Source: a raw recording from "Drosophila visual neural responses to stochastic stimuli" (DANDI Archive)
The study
The authors image neurons of the motion-detection circuit in the optic lobe of living Drosophila by two-photon microscopy while the flies view visual stimuli. They alter ion channel expression in single cell types to ask how the timing of excitatory and inhibitory inputs to the direction-selective T4 and T5 cells relates to the speed tuning of motion detection.

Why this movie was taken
It is one recording of many, from a female control fly with no manipulation listed (Mi1_ArcLD); other flies express the sodium channel NaChBac in Mi1. Mi1 neurons, excitatory medulla inputs to T4, carry the voltage indicator ArcLight, which dims slightly on depolarisation. One greyscale fluorescence panel, 930 nm excitation. The clip is an excerpt (raw frames 3991-4770 of 8497), 4 raw frames averaged per movie frame, about 0.31 s apart, 0 to 59.69 s at the stated 13 Hz (the series header says 3 Hz, taken to be an error). Stimulus content and timing in the clip are not stored; scale is not recorded. Frames appear already motion-corrected, with possible black margins or jumps; 1 px smoothing, fixed contrast, no bleaching correction. Voltage signals may be too small to see; horizontal stripes or uniform flicker are probably stray stimulus light. The clip was not chosen for its content and may be uneventful.

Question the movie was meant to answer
How does the ArcLight fluorescence of Mi1 neurons in an unmanipulated fly behave over time during a visual-stimulus session, and is any change visible in this clip?

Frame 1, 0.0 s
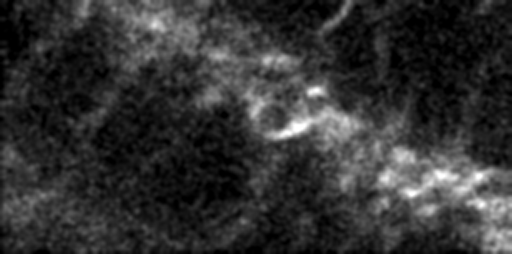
Mi1 neurons repeat once per column across the fly's medulla, so each one reports on roughly one point in visual space. From other work, L1 releases glutamate onto Mi1, and the inhibitory channel GluClα helps invert the signal: when light brightens, L1 releases less and Mi1 depolarises. The inversion is not a single synapse, because Mi1 keeps its ON responses when it alone loses GluClα (PMC6845231). Mi1 then excites T4 dendrites in the deepest medulla layer (PMC5435463). T4 combines this input with slower or inhibitory inputs from neighbouring columns, so the time course of Mi1's voltage should influence which speeds T4 prefers. The wider study tests this by adding NaChBac to Mi1; this control fly supplies the unmodified voltage signal.

ArcLight sits in the membrane and dims on depolarisation, so an ON response should appear as a brief dip. Here the indicator marks a patchy oblique band, brightest where membrane is dense, which is probably a medulla layer holding Mi1 arbors. The small rings with dim centres within it could be membrane-labelled profiles such as cell bodies, or processes wrapped around unlabelled tissue. The thin strand outside the band is perhaps a neurite.

The labelled tissue looks intact, but brightness also depends on expression and membrane density, so one frame cannot give membrane potential. It serves as the reference for later change, not necessarily a resting state, because the stimulus at this moment is unknown.

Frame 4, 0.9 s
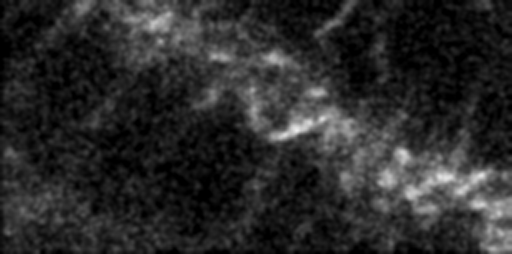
The Mi1 arbors dim together over this second: their ArcLight signal falls by about 16% from 0.0 to 0.9 s. Depolarisation would dim ArcLight this way, and a stimulus that brightened the whole screen could drive neighbouring columns together. Yet the faint label across the dark gap falls by about 20% and the dark tissue beside the band by about 12%, so the loss is spread nearly evenly over strong and weak tissue. A change in excitation or light collection would do that too, and no voltage-insensitive label is present to tell the two apart.

The size argues for caution. In cultured cells ArcLight changes by about 35% for a 100 mV step (PMC3842285), so 16% would need tens of millivolts in a neuron that usually signals with graded potentials.

The arbors keep their layout. The ring's outline becomes harder to see while the process along its lower edge persists, but with less light and strong photon noise this needs no change of focus. Signals in single columns could still be hidden, since averaging over 0.31 s would flatten any brief response.

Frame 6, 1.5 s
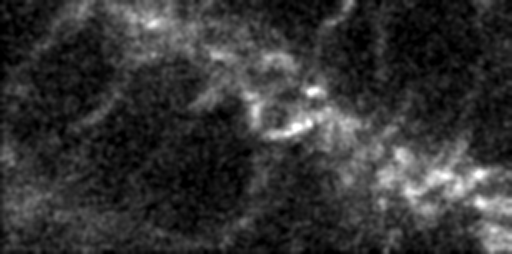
The Mi1 arbors brighten together by 1.5 s, rising about 19% from their level at 0.9 s and so returning to where they began. Hyperpolarisation after a shared depolarisation would give this order, but the faint label across the gap and the dark tissue beside the band rise by about a quarter as well, so a common change in excitation or light collection fits at least as well. The labelled membrane keeps the same pattern, so a moving brain is not needed to explain the recovery.

The thin neurites on both sides of the band seem to lengthen, bend, appear or fade from frame to frame. Their signal is so weak that photon noise breaks them up differently each time, so no rerouting of a process, or even a change of focus, should be read from single frames.

The neurites run roughly across the band, as expected if some are Mi1 axons, which in other work run along a column and link arbors in several medulla layers. Whatever its cause, the shared swing in brightness took only about half a second to reverse.

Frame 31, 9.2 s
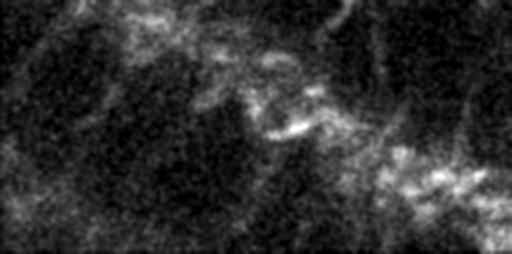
The Mi1 population keeps a steady long-term average over these eight seconds, but its ArcLight signal swings briefly and repeatedly. It falls to a trough at 4.3 s, climbs by about 26% to a peak at 5.8 s, and dips again at 8.0 s before recovering by 8.9 s. Each swing lasts about a second or less and involves the whole layer. Mi1 cells driven in unison by full-field flicker could behave like this, with dips as depolarisations. However, the weakly labelled and dark tissue swings in proportion, and so large a change would be surprising for graded Mi1 potentials, so a shared change in excitation or light collection remains at least as likely.

The clumps in the densest part of the layer, probably dendritic or synaptic swellings, keep their places. Once the shared swing is allowed for, their separate flicker is mostly no larger than photon noise, so it gives no sign of columns responding differently. The thin neurites also keep the same paths, without drift or remodelling.

In other work, Mi1 carries graded responses to contrast changes. Separating such responses from this common signal would need stimulus timing or a voltage-insensitive reference.

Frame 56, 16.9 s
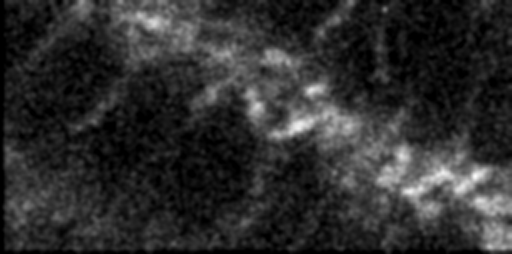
The Mi1 arbors show no sustained voltage change between 9.2 and 16.9 s, but they go on brightening and dimming together. The sharpest step is from 10.8 to 11.1 s, when the signal drops by about 20% in one frame and stays low until about 12.0 s, before rising again to a peak at 12.9 s. A shared depolarisation would dim ArcLight in this direction. The labelled layer, the faint label across the gap and the dark tissue all drop by similar fractions, though, so a common change in excitation or light collection is not excluded.

The swellings appear to merge into an oblique ridge and separate again from frame to frame. Once the shared swing is removed, most of this is no larger than photon noise, so it needs neither voltage nor focus as an explanation. The registration margins stay thin and the ring and main neurites keep their arrangement, so brain movement is slight.

In other neurons, NaChBac adds a slowly inactivating sodium current that can prolong depolarisation, although in Kenyon cells it lowered excitability (PMC12487611). This control fly lacks it, but without the stimulus these swings cannot be turned into a Mi1 response time.

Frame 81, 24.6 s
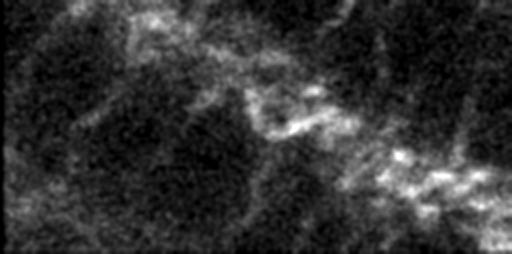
The Mi1 arbors hold no lasting new level, but their shared signal changes character here. It dips briefly by about 9% of its average at 18.8 and 21.5 s, then from 22.5 to 24.6 s stays about 6% above average for some two seconds. Hyperpolarisation of the whole population could brighten ArcLight this way. The weakly labelled tissue brightens too, so a slow change in excitation or light collection is equally possible.

The process meeting the densest swellings looks easier to follow from 22.2 s through 24.6 s. It was already present before, and once the shared brightening is removed its contrast rises only by about a tenth. An adult neurite would not grow in a second; more light, together with perhaps a very small shift in depth, is enough, and nothing shows that the brain settled at a different level.

The spot near the swellings is bright at 18.2 s, duller from 19.4 to 23.4 s and bright again at 24.6 s. Its neighbours do not follow that sequence, and photon noise in so small a structure could explain much of it.

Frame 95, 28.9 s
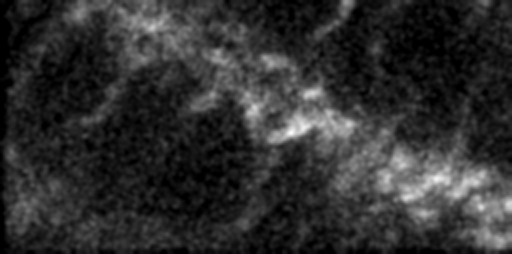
The brain is being carried steadily out of place while the Mi1 arbors lose their brighter spell. The registration margins begin to widen on two adjoining sides at about 25.5 s, are widest from 27.7 to 28.6 s, and shrink sharply at 28.9 s. Over the same stretch the shared ArcLight signal declines by about 12%, from a peak at 25.5 s to near its average by 27.1 s, and then stays almost level while the displacement is greatest. Brightness and displacement therefore do not track each other. A slow population depolarisation could dim ArcLight, but the dark tissue fades by much the same fraction, so the cause stays open.

The thin neurites seem to fade at 27.4 s and return by 28.3 s. Their signal varies by about as much as photon noise would make it, so no brief slip of focus need be read into this.

By 28.9 s the swellings look less separate and the ring's lower edge broader. The brain was probably caught between two positions during the averaging, which would smear them and mix voltage signals from neighbouring arbors.

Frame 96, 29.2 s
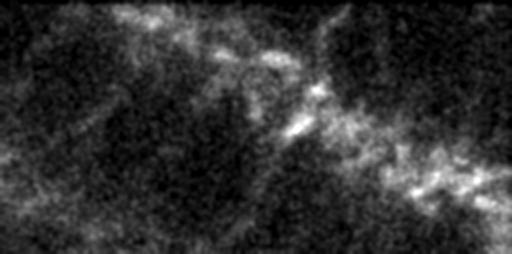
The Mi1 layer jumps to a new optical section within one frame, which supports the earlier reading that movement smeared it at 28.9 s. The registration margin closes at the side and opens at the top, so the brain has swung back past its usual position. The process along the ring's lower edge narrows into a short, bright rod, the bar above the ring and the spot beside it become bright and compact, and the ring's side wall fades. Adjoining membranes that change in opposite directions fit a new section better than voltage.

On top of this, the whole field brightens by about 8%, in labelled arbors and dark tissue alike. Hyperpolarisation would brighten ArcLight, but a response cannot be separated from a change in light or from the jump itself.

With this section, the strand outside the layer reaches almost to the spot, and the spot, rod and faint neurite beyond roughly line up across the layer. They could belong to one Mi1 axon with swellings, as expected for a columnar cell. If so, part of the "ring" may be neighbouring neurites around unlabelled tissue rather than a cell body, though overlapping cells remain possible.

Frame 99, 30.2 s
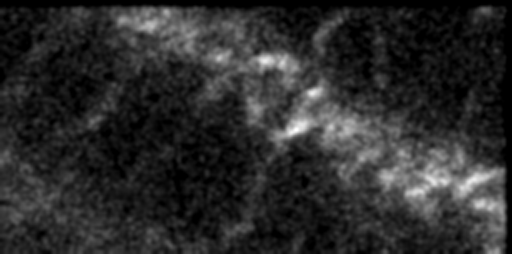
The Mi1 arbors dim together by about 13% between 29.5 and 30.2 s, the direction expected for depolarisation. The fall is nearly equal in the layer, in the faint label across the gap and in the dark tissue, so it could equally be a drop in excitation or collected light.

This fall comes on top of a real change of section. From 29.2 to 30.2 s the brain stays swung past its usual position, with margins at the top and now at the side opposite the earlier one. Relative to the rest of the layer, the bar above the ring stays clearly brighter than before the jump, the side wall and dim centre stay fainter, and the dense swellings keep an altered outline. Those local differences come from membrane at another depth or tilt, whereas the even dimming does not.

The single-axon idea gains partial support. A faint bridge links spot and rod from 29.5 s, and the neurite below can be followed almost to the rod. The strand outside the layer, however, ends short of the spot, so that connection stays unproven. The ring's side wall is faint but visible at 30.2 s, leaving an enclosed dim centre, so a cell body or neurites around unlabelled tissue both remain possible.

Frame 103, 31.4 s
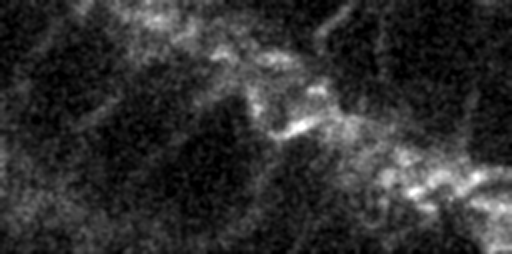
The Mi1 arbors return close to their earlier optical section while their shared signal goes on swinging. The margins shrink and are gone by 30.8 s, the dense swellings regain their usual oblique layout, and the bar above the ring loses most of its extra brightness. The return is probably incomplete, because the bar remains somewhat brighter, and the side wall and dim centre somewhat fainter, than before the jump.

Across the layer, ArcLight rises by about 9% at 30.5 s, falls by about 10% at 30.8 s, stays low at 31.1 s and is back to average by 31.4 s. These swings continue after the brain has come back, so movement is not their cause. Depolarisation could produce the dips, but the dark tissue follows them, and a shared change in excitation or collected light explains that too. The duller frame at 30.2 s did not begin a sustained depolarisation.

The single-axon idea weakens. With the usual section restored, the rod, the side wall and faint membrane toward the spot again enclose the dim centre, more like a border around unlabelled tissue than one axon with swellings, though a cell body remains possible.

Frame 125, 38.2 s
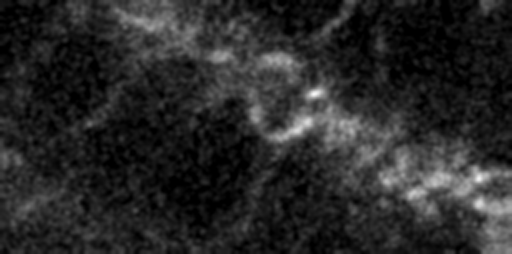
The Mi1 arbors show their deepest shared dimming so far at the end of this interval: between 36.9 and 38.2 s the ArcLight signal falls by about 16%, most of it in the last frame. Smaller dips pass at 33.2 to 33.5 s and 35.7 s, and a peak at 35.1 s. Depolarisation could dim the layer this way. The fall is spread almost evenly over the swellings, the ring, the label across the gap and the dark tissue, the margins stay closed and the layout is unchanged, so lost focus does not explain it. A drop in excitation or collected light does, and so large a change would need tens of millivolts if it were voltage alone.

The process meeting the swellings is hard to see at 38.2 s, but its contrast there is within noise of its usual level, so it has not left the section.

The rod and the ring's side wall join around the dim centre through most of the interval, further favouring a membrane border around unlabelled tissue over one axon. In other work, Mi1 cell bodies lie in the cortex outside the medulla neuropil, so a cell body here is unlikely. Neurites surrounding other cells' processes or a trachea would fit, though neither can be identified.

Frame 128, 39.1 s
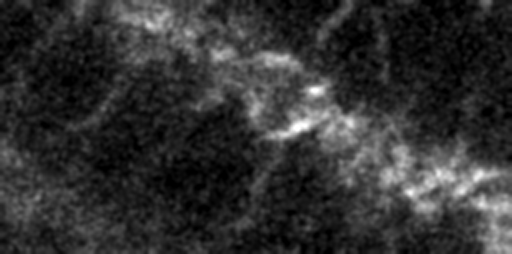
The Mi1 arbors stay dim at 38.5 s and then recover together, gaining about 21% between 38.2 and 39.1 s. The dimming therefore lasted at least two frames, so it was not photon noise in one frame, and it was not the start of a sustained depolarisation. Repolarisation would brighten ArcLight on this time scale. The label across the gap and the dark tissue rise by about a third as well, which a recovery of excitation or collected light would also give, so voltage is not shown.

The layout of the swellings does not change as they brighten, so they look crisper mainly because more light is reaching the detector, not because focus has returned. A thin neurite outside the layer becomes traceable at 38.8 and 39.1 s for the same reason.

The rod looks straighter by 38.5 s and its link to the ring's side wall fainter. At this light level that link is hard to separate from photon noise, so it does not reopen the question of the border: Mi1 membrane most probably still surrounds the dim centre, whether as one curved process or several that meet there.

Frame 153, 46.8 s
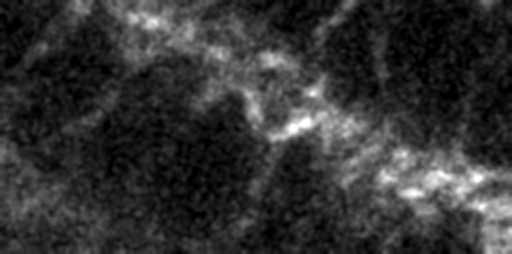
The Mi1 arbors go through another large shared swing. Their signal peaks at 40.0 s, dips at 42.8 and 44.3 s, falls to a trough at 45.8 s about 21% below that peak, and regains about 22% by 46.8 s. Depolarisation would dim ArcLight and repolarisation restore it within a second. The swellings, the ring's part of the layer and the label across the gap change by similar fractions, and the dark tissue changes in the same direction. No registration margin opens, and the layout does not change, so brain movement and focus are not responsible. What remains is a shared voltage change or a shared change in excitation or collected light, which the single indicator cannot separate.

The swellings, spot and rod seem to dull at slightly different moments, but those differences are about as large as photon noise and do not show that columns respond in turn. The full recovery argues against substantial bleaching or loss of healthy membrane over these eight seconds.

The rod joins or nearly joins the ring's side wall from 40.3 s onward, in keeping with Mi1 membrane bordering this dim centre.

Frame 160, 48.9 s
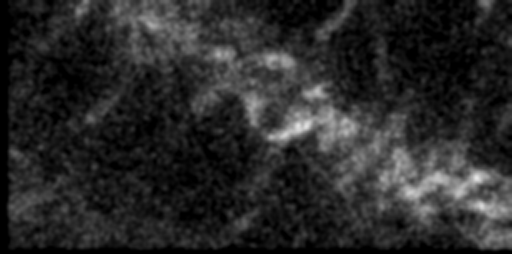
The Mi1 arbors dim together twice, once with the brain still and once as it moves. The shared signal falls by about 15% from 46.8 to 47.7 s with no margin open, recovers by 48.3 s, and falls again by about 11% to 48.9 s. Depolarisation would dim ArcLight in this direction. The dark tissue falls by a similar fraction both times, however, so a change in excitation or collected light remains possible.

The registration margins open at 48.6 s and widen at 48.9 s, so the second dip coincides with movement. Equally large dips have come without movement, and large displacement has come without a dip, so the coincidence does not make movement the cause. The swellings look softer and joined at 48.9 s mainly because less light leaves them closer to the noise.

This still matters for interpretation: if the fly moves in response to the stimulus, motion would be time-locked to it, and averaging repeats alone would not remove any false changes it caused. Mi1 membrane still borders the dim centre throughout, supporting a stable arrangement there.

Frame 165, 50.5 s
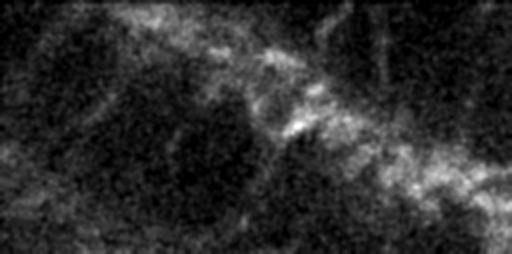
The Mi1 arbors stay dim at 49.2 s, regain about 10% by 49.8 s, and are again somewhat below average at 50.5 s. Every labelled region and the dark tissue share this course, so it fits either a population voltage change or a change in excitation or collected light.

Meanwhile the brain holds a displaced position. The side margin stays open from 48.9 s and narrows gradually through 50.2 s, while the zigzag of swellings keeps its usual layout. By 50.5 s that margin has closed, a thin one has opened at the top, and the swellings have spread into a softer patch. The bar above the ring brightens while the rod shortens and steepens, so a depth or tilt change has brought different membrane into the section. This repeats the earlier episode: displacement one way, then a quick swing the other way with the same bar brightening. A sustained muscle contraction that then relaxes could do this, though that is a guess.

The dim centre becomes more fully enclosed by membrane, and the neurite beyond the rod nearly reaches it. That keeps a passing process and a shared border compatible.

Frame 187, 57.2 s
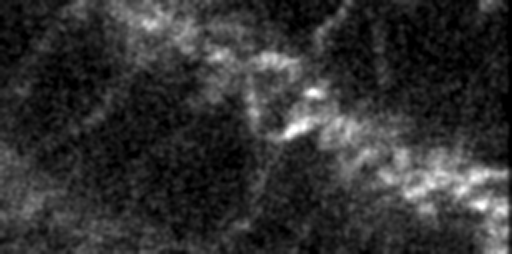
The Mi1 layer settles after a second swing of the brain, and its shared signal stays calmer than before. Margins at the top and the far side are open until 51.4 s, and while they are, the swellings form a soft patch and the bar above the ring is bright. When the margins close at 51.7 s the oblique, roughly parallel ridges return and then keep their arrangement through 57.2 s, so they are probably the ordinary layout of neighbouring Mi1 branches. The return is not complete: the bar stays brighter, and the side wall and dim centre fainter, than before the brain moved, so the section has probably shifted slightly for several seconds.

The shared ArcLight signal climbs back to average by 51.7 s, dips by about 7% at 54.8 s and is slightly above average at 57.2 s. The direction at the dip is that of depolarisation, but its source is as uncertain as before.

The neurite beyond the rod seems to vanish at 56.0 s and to reach the dim centre's border at 57.2 s, which photon noise can explain. The side wall extends toward the bar, supporting several Mi1 processes around a larger unlabelled space. Small, fast responses remain unresolved.

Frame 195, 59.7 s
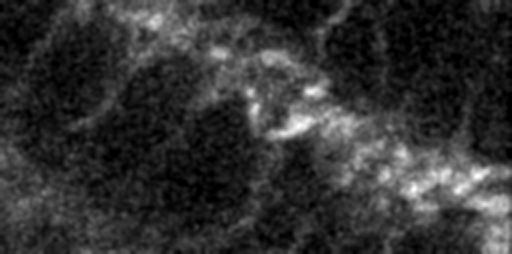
The Mi1 arbors end the clip with their layout intact and their shared ArcLight signal a few percent above average and unusually steady, between about 3 and 6% from 57.2 to 59.7 s. The ridges of dense swellings keep their places. In the last frame the bar above the ring dulls while the side wall, faint at 58.2 and 58.5 s, brightens into two beads. Because adjoining membranes change in opposite directions, a small depth shift, with photon noise, is a better reading than voltage.

Faint membrane now links the bar to the spot, supporting several processes around one unlabelled space.

Over the minute, this unmanipulated fly's Mi1 signal is steady in its long-term average, without evident bleaching, but it is not constant. The whole layer brightens and dims together by about 6% (standard deviation), with extremes near 15% above and 17% below average, mostly for a second or less. The pattern of membrane does not change with these swings and brain movement does not predict them, so focus is not the cause. Shared Mi1 voltage could contribute, but dark tissue follows in proportion, so changing excitation or light collection is at least as likely. Stimulus timing and a voltage-insensitive label are needed to decide.

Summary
Mi1 neurons, one per medulla column, pass brightness increases to T4. From other work, light reduces L1's glutamate release, which helps relieve inhibition of Mi1, though other synapses contribute (PMC6845231); Mi1 then depolarises and excites T4. The time course of that voltage should help set which speeds T4 prefers. ArcLight in the Mi1 membrane dims on depolarisation.

Here the Mi1 arbors form a patchy layer that keeps its layout and long-term average from 0 to 59.7 s, without evident bleaching (about 2% drift). Within that average the whole layer brightens and dims together, with a standard deviation of about 6% and extremes of +15% at 5.8 s and -17% at 38.2 s. Most swings last a second or less; one bright spell lasts about 4 s (22.5 to 26.8 s). Separately, the brain moves in two episodes, 25.5 to 30.5 s and 48.6 to 51.4 s. At their ends (29.2 to 30.2 s and 50.5 to 51.4 s) different membrane enters the section. Most other flicker of single swellings and neurites is no larger than photon noise.

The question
The movie answers the question partly. Mi1 ArcLight fluorescence in this unmanipulated fly has a steady mean, but a change is clearly measurable: brief swings shared by the whole layer. They are not focus or movement, because bright and dim frames show the same membrane pattern and displacement does not predict brightness. They could include a population voltage response, as expected if the stimulus flickered across the whole screen. However, dark tissue follows in nearly the same proportion, and the full range, about 30%, approaches what ArcLight shows for a 100 mV step in cultured cells (PMC3842285). A shared change in excitation or light collection is therefore at least as likely. Two other control recordings swing in the same way; a third control and two NaChBac recordings do not, so the difference cannot be assigned to NaChBac. No separate column responses can be resolved. Stimulus timing, full-rate traces and a voltage-insensitive label are needed.

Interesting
The shared swings reverse within about half a second and show no clear rhythm. If they are voltage, Mi1 cells in many columns were being driven together. My confidence in the swings is high and in a voltage origin low. Correlating the layer's trace with the stimulus record would test it directly: a voltage response should follow light increases with a dip, while laser or collection changes should not.

Both episodes of brain movement follow the same sequence: displacement held for a second or more, then a quick swing the other way, during which the same bar of membrane brightens. After the first episode the section never quite returns. This could reflect muscle or gut activity, perhaps behaviour evoked by the stimulus. I am confident of the movement, but its cause is a guess. Filming the legs, proboscis and abdomen would test it.

Mi1 membrane borders one dim space for most of the clip. It could be a trachea, a glial process or another neuron's large neurite. I am fairly sure the border is stable, but unsure what it encloses. A z-stack with glial, tracheal or general neuropil labels would tell.

Faint label lies across a dark gap from the main layer, and thin neurites enter that gap. In other work, Mi1 arborises in several medulla layers, so this could be another arbor layer of the same cells. My confidence is low. Labelling single Mi1 cells and tracing them in depth would test it; if so, response timing could be compared between layers.

